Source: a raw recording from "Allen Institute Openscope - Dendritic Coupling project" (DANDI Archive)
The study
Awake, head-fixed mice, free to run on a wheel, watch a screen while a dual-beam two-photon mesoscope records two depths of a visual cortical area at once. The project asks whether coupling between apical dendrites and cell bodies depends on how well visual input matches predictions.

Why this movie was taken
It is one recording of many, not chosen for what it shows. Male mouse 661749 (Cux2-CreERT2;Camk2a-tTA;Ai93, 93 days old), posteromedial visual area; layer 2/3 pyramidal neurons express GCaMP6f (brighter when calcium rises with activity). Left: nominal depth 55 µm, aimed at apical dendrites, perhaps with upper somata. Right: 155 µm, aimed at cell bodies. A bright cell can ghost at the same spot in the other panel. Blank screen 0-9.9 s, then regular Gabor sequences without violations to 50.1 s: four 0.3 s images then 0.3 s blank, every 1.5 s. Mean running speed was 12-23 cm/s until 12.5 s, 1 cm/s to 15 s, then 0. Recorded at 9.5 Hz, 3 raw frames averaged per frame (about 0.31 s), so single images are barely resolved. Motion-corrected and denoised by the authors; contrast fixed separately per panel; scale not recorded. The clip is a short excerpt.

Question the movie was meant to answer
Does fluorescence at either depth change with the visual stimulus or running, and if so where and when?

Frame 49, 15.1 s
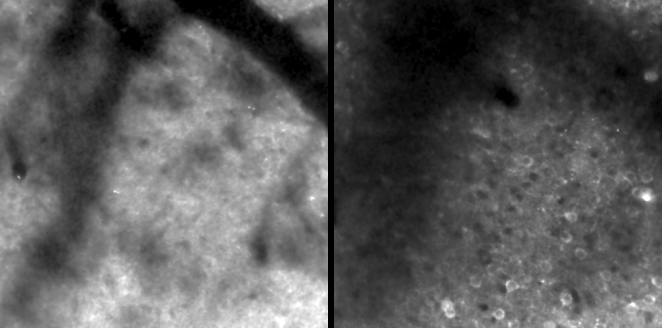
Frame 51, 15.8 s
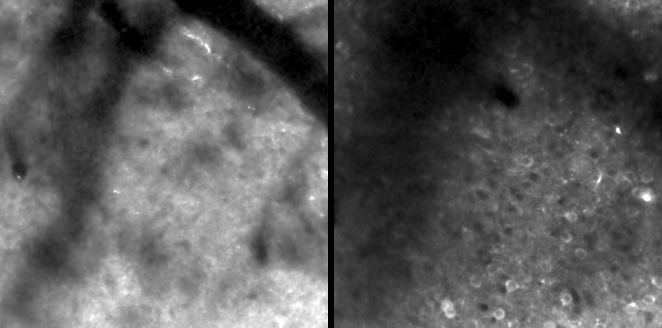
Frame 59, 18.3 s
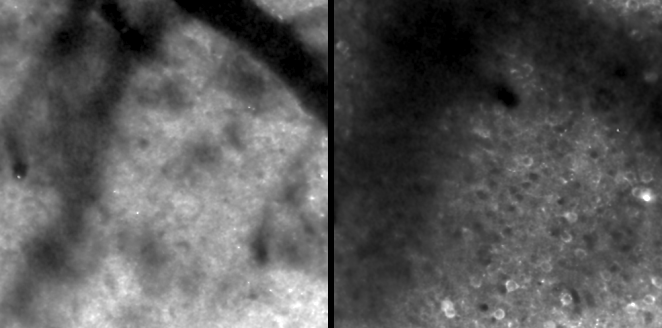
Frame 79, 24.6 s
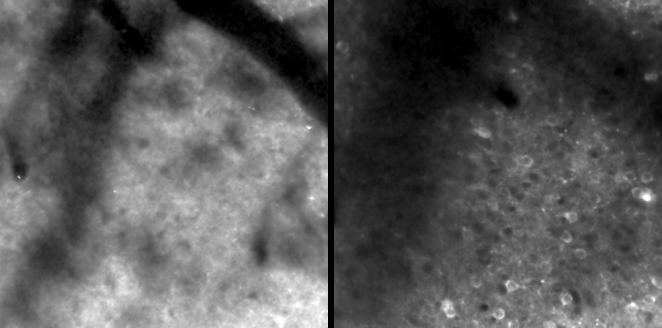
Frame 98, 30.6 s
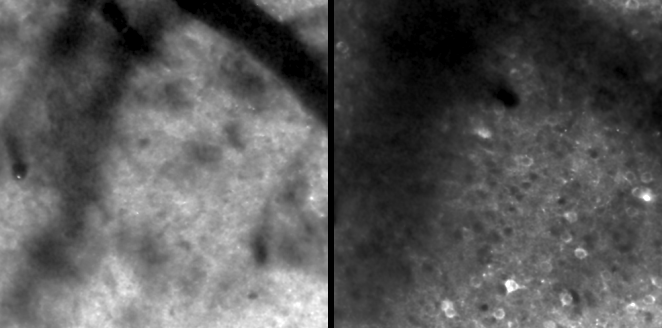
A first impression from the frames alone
Laterally separated fine processes at two depths repeatedly light up as one unit, with smaller events confined to the deeper plane. Seen: the same shallow branches and the same deep spot and streak brighten together three times (near 15.8, 32.8 and 39.4 s). Weaker spot events near 19.9 and 45 s leave the shallow branches dark. The sites are offset sideways as well as in depth, so a ghost cannot explain the whole set, although one shallow point over the spot may be a ghost. Inference: this could be one neuron in which only larger events reach the upper arbor visibly, which is the graded coupling the project asks about. The beaded outline also fits an axon of a labelled layer 2/3 cell, which the notes hardly considered, or several coactive cells.

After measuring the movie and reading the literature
Nerve fibre pieces flash together at two depths
In one mouse's visual cortex, fine nerve-fibre pieces at two depths, well to the side of each other, flashed together three times, while two weaker flashes were seen only in the deeper layer; whether the pieces belong to one cell is likely but not proven.

What could not be tested comes first: no z-stack, soma or un-denoised full-rate recording is available, so neither the identity of the fibre nor the cause of the missing signals can be settled here.

Layer 2/3 pyramidal neurons send dendrites to the surface, and the project asks how far activity in the lower part of a cell reaches the upper part. In this movie a spot and a streak in the 155 µm plane brighten together with a long process and two segments in the 55 µm plane, well to one side, in 3 of 5 events. Correlation maps find this without hand selection; spot and long process correlate at 0.91 at zero lag, at most 0.35 at distant lags. Ghosting cannot explain it, as the sites do not overlap and the other plane is dark there.

In the other 2 events the long process stays near the noise. The clean case is 45 s: both deep sites reach 37-38% of the later large events, the shallow ones 9%. A 38% copy of the shallow waveform is detected in 58 of 58 quiet windows, though only after denoising. At 19.9 s the streak was weak too. The group is not one fixed unit: a third deep site joined once, and a distant shallow site at the edge brightened as well.

The same mouse eight days later gives partial support. Deep registration is sharp, and a bright site lies about 3 px from the predicted spot, co-active with an offset shallow site (r 0.94). But shallow registration is ambiguous: that site lies 1.6 to 14.2 px from the straight line between the old sites, so I withdraw the straight-fibre argument. There 1 of 2 small events drops out above and the other does not, so size alone does not decide. The session eight days earlier showed no matching group, and 4 of 23 bright deep sites have some offset partner anyway.

I favour one layer 2/3 neuron (0.6), perhaps an oblique dendrite (0.45). An axon or several neurons remain possible. Projection is not involved, but three-frame averaging hides timing, the excerpt gives only five events, clipping affects the spot, and denoising could have erased small shallow signals. A focus shift is not excluded.

Loss of small events with distance is known in layer 5 (PMC6974354), and layer 2/3 dendritic events mostly follow global ones (PMC6821494). What is left is one unidentified layer 2/3 example, worth testing in the full recording.

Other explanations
1. Measurement nonlinearity making proportional small events invisible (about 0.45 as a material part of the drop-out; compatible with one neuron). For: GCaMP responds supralinearly (established knowledge); the movie is denoised and averaged. Against: spot and streak shrink together at 45 s; a 38% waveform is detected 58 of 58 times, but only after denoising. Not separable without raw data.
2. Several co-active neurons (about 0.2). For: right-edge shallow site, once-only deep site, 4 of 23 deep sites with partners. Against: zero-lag r 0.91-0.95 and the deep-site match across sessions.
3. Axon of a labelled cell (about 0.2). Thin, no soma seen; no spine or bouton test possible.
4. Ghost (below 0.03 for the set): sites 130-160 px apart, same positions dark in the other plane.
5. Focus change (about 0.1 for the drop-out): the shallow baseline was higher around the large events than at 45 s. Epoch similarity shows no clear step, but that test had no positive control.
6. Running or stimulus: all three large events fall during Gabors and after running slowed; three events cannot test it.

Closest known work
Nearest: PMC6974354, Francioni 2019 (opened in passages). Same: awake mouse visual cortex, strong soma-trunk-tuft coupling, about 40% of somatic events lost with distance and small amplitude; the Video 2 caption describes trunk events not detected in the tuft. Differs: layer 5, GCaMP6s, identified compartments, V1. Left as new here: only a single, unidentified fibre group in layer 2/3 of area PM in a two-plane recording.
PMC6821494, Kerlin 2019 (passages). Same: layer 2/3, GCaMP6f, dendritic events mostly coincide with global ones. Differs: motor cortex, soma in view.
PMC8979587 (passages). Same: layer 2/3 branches where action-potential calcium fails. Differs: patch recording.
PMC10860604 (passages). Same project family, line and indicator. Differs: V1, planes not from the same neurons.
PMC10192216 (abstract only). Waters 2003 was seen only as a citation.

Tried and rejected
Ghosting as cause of the set: no same-position signal. ROIs chosen by correlation: biased to slow noise, replaced by event-1 ROIs. One-sided baselines inflated the 19.9 s shallow value (7.3; two-sided -1.8). Principal components as a focus test: uninformative. Automatic pair search: finds the main group but misses the later-session one, so its negatives carry little weight. Straight-fibre geometry across sessions: withdrawn, depends on an ambiguous shallow alignment. My earlier view that the later shallow plane is deeper rests on visible cell bodies only; texture matching to either main plane was weak (0.20 and 0.15). Earlier session: spot position weak (19 units), streak and low positions 46 and 35 units, largest correlated shallow patches 0, 20 and 15 px, not verified as the same group.

